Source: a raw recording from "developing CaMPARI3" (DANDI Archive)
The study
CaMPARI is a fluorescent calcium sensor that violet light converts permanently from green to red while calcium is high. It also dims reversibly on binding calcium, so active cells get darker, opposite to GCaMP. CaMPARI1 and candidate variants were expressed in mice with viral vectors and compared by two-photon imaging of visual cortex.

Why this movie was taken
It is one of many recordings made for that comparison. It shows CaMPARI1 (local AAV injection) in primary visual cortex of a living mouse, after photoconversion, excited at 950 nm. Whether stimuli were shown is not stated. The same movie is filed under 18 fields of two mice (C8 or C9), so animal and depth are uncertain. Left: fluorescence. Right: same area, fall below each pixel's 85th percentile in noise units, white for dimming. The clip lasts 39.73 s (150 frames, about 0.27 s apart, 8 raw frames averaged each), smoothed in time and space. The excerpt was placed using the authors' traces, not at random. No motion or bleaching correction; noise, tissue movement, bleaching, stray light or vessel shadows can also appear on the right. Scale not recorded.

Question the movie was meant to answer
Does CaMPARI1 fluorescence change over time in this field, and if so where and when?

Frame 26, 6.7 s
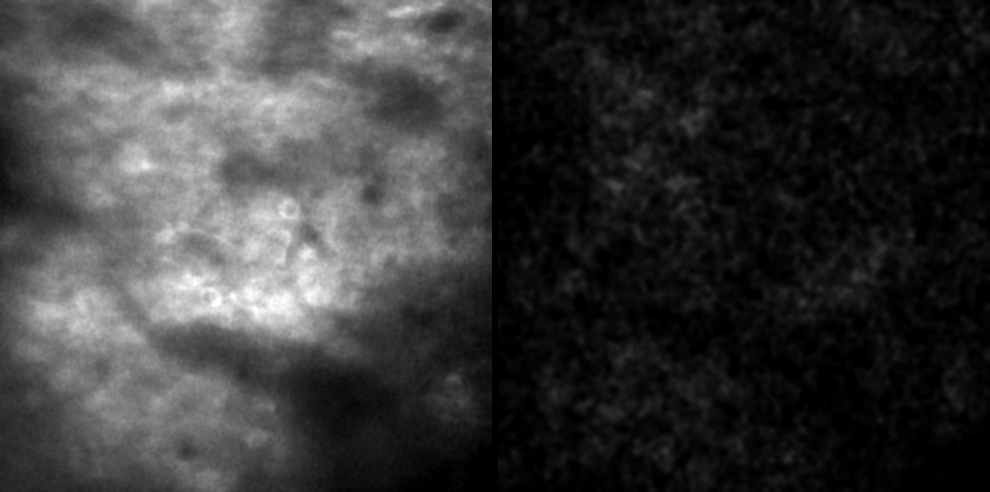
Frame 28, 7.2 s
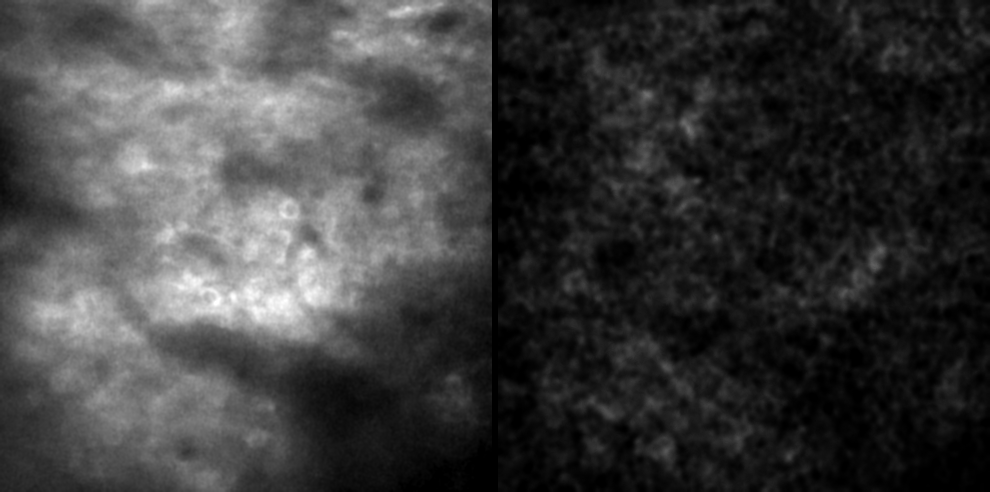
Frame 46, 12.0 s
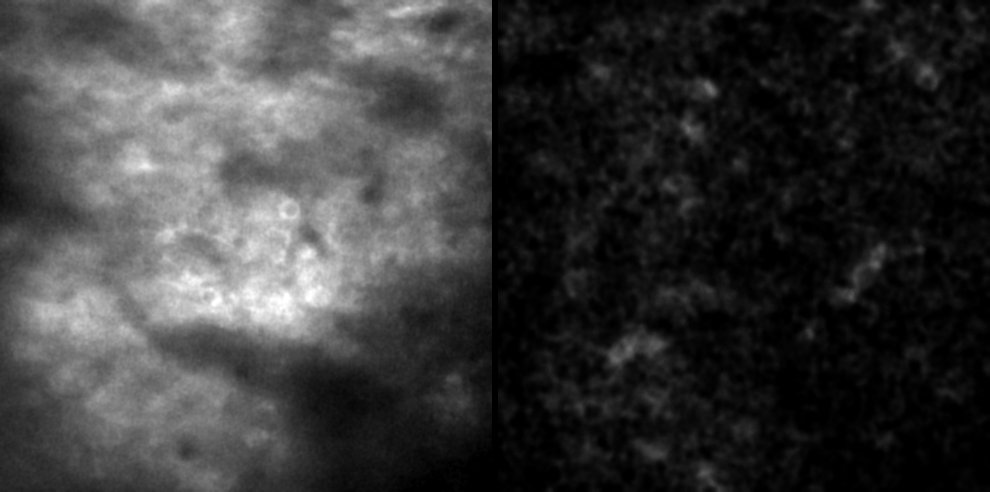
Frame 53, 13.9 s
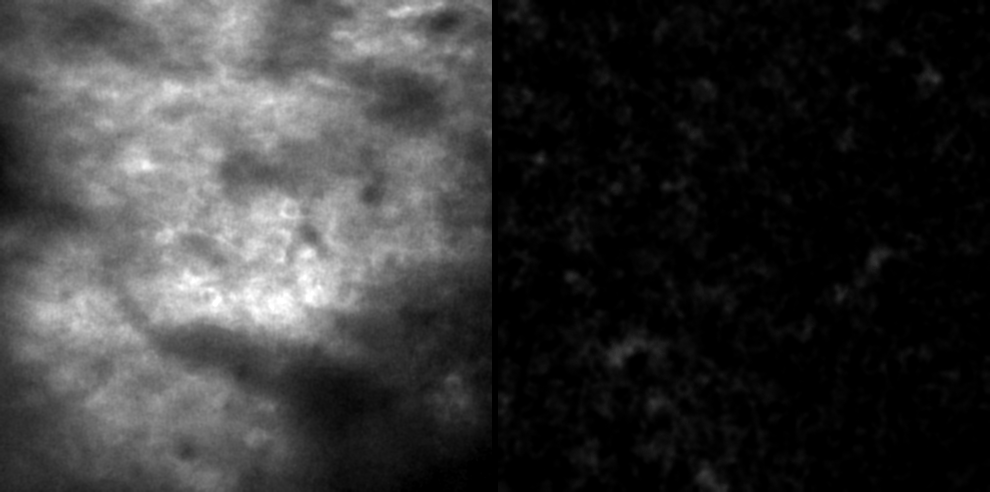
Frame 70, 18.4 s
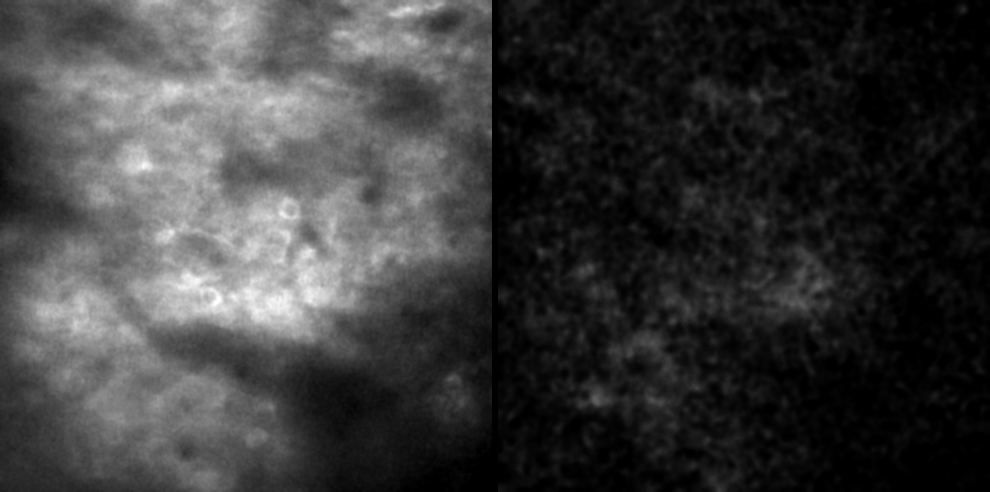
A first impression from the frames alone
Each response recruits a different, partly overlapping set of sites, and the last two resemble each other more than the first. Seen: the first response is led by the streak, a patch in the upper neuropil and the arc near the thin vessel-like shadow, while the outer-flank cluster that later becomes prominent does not stand out. The second recruits the ring-like cell's core, the outer cluster and a set of upper patches, one of which lies where the first response's upper patch was. The third keeps the outer cluster and an upper edge patch, but the shared upper patch is only diffuse and the streak is mostly missing. Inference: overlapping membership fits neurons with different stimulus preferences, or changing spontaneous assemblies. One light or blood signal repeated three times would give the same map each time. Three responses are too few to separate these.

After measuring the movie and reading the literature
Each visual response dims a different spot set
In one 40-second clip of mouse visual cortex the whole field dimmed three times, 12 seconds apart, and each time a different, partly shared set of small spots dimmed most, which fits a repeated visual stimulus although what the mouse saw is not recorded.

Limits first. This is one field and three dips. No stimulus list, no repeats of a known stimulus and no activity-independent marker exist here, so cause is untested. The 12 s clock holds in 2 of 4 movies that did not help to set it and fails in 2. The greater likeness of the last two dips shrinks to 0.35 against 0.25 and 0.23 with post-dip baselines.

CaMPARI1 dims when calcium rises, so a spot that darkens in one dip and not in another points to different active tissue, if blood and movement are excluded. On the fluorescence panel, registered and returned to raw units, three dips of about 8% come about 12.0 s apart. Under that shared fall, sites differ. The small ring-like cell falls 13% extra in the second dip only. The outer-flank cluster is missing in the first (0.5%) and strong in the next two (9-11%). The shared upper patch goes 8.5, 4.4, -1.0%. Of 15 traced sites, 10 change by more than the largest sham change of 5.7 points, though the sites were chosen from the maps. The streak, its upper end, arc and edge patch do not pass, and the reader's 'mostly missing' streak is wrong.

The second and third maps are the most alike under every baseline, lag, scale and mask tried. The first map is clearly apart; second against third differ at named sites, but their best half-map correlation (0.48) equals the third's own reliability.

Timing favours a stimulus over spontaneous assemblies. A grid from this movie and rec_15977367 predicted all three falls in rec_15977332 and three of five in rec_15977580, which was recorded during stimulation. Earlier CaMPARI1 work used 4 s gratings in 8 directions with 4 or 8 s of grey; 4 plus 8 makes 12 s. Direction preference and trial variability cannot be separated.

Could processing make it? Averaging 8 raw frames and 0.4 s smoothing blur time but cannot switch sites between dips. The right panel's threshold does not matter, because I measured the left. The excerpt was placed on the clearest local dip, which can exaggerate one site's size but not the different membership of many. Drift adds to the maps. Blood probably adds to the broad haze, since gratings lower even GFP signals. A coarse sharpness check shows no focus change, but axial movement is not excluded.

Different map per dip repeats in 2 of 5 other movies, both CaMPARI1; three are untestable. Tuned CaMPARI1 dimming in V1 is published (PMC9871923), so this is ordinary. What is left is a single-trial description and a stimulus clock the archive does not store.

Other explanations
1. Spontaneous assemblies. For: 2 of 4 independent movies do not fit the clock. Against: fixed phase from recording start in 2 of 4 and the regular intervals here. About 10% for timing. Trial-to-trial variability within stimulus responses remains about 25-30% as the main cause of map differences.

2. Blood absorption. For: grating onset lowers GFP fluorescence in two-photon imaging of V1, and hemodynamic effects are spatially heterogeneous; a fall of about 4.5-5% appears even in the darkest tenth of the field; darkest-region half-fall is later than bright tissue by only 0.0-0.4 frame, so no separable delay. Against as cause of site differences: cell-sized sites differ by up to 13 points between dips of equal field depth. Share of broad haze about 50%; site differences about 10%.

3. Movement or focus. Lateral displacement varies with the dips but is at most 0.14 px from the mean; gradients plus brightness explain at most 5.2% of map variance; sharpness is unchanged in two dips and 0.0381 to 0.0378 in the third, within its spread of 0.0004. Axial movement is not excluded by this coarse measure. About 6%.

4. Drift, noise, display, excerpt. Drift contributes to maps and to likeness. As sole cause about 4%: site differences exceed sham changes at 10 of 15 sites.

5. Stimulus light leak would normally brighten and would not pick cell-sized sites (inference). Under 2%.

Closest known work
Nearest: PMC9871923 (opened passages). Same: CaMPARI1 dimming in mouse V1, 8 grating directions, 4 s plus 4 or 8 s grey; 12.5% of cells tuned, 8.6% oriented; Fig. 4A caption describes traces of tuned and oriented cells. Differs: per-cell statistics over 5 repeats, not single-trial field maps, and not this movie. Left as new: only this single-trial description and the unstored 12 s clock, a technical detail.

PMC6202339 (opened passages): CaMPARI2, 8 directions, cells with different tuning (Fig. 4b caption); other sensor.

PMC5519560 (opened passages): V1 neuropil patches respond to gratings and carry direction information with OGB and GCaMP6s; other sensors.

PMC12119086 (opened passages): grating-evoked GFP decreases from blood; the main rival for the haze.

PMC10570384 (opened passages): 4 s grating plus 8 s grey for CaMPARI2 photoconversion; same timing, other purpose.

PMC4974656 (search result only): weak clustering of tuning in mouse V1.

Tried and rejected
Lateral movement as cause of map differences: registered and regressed, little change. One cluster, one moment or one smoothing scale driving the order: no. Drift driving the order: order kept with pre, post and two-sided baselines, but sizes change. Sham windows between dips: changes up to 5.7 points, so differences of the streak, its upper end, arc, edge patch and a right patch are not claimed. Blood delay in shadow tissue: not separable. Clock in all movies: fails in rec_15977578 and rec_15977346. Map test in rec_15977346, rec_15977578, rec_15977580: reliability too low. Negative site-level correlations from peak picking: biased, not used.

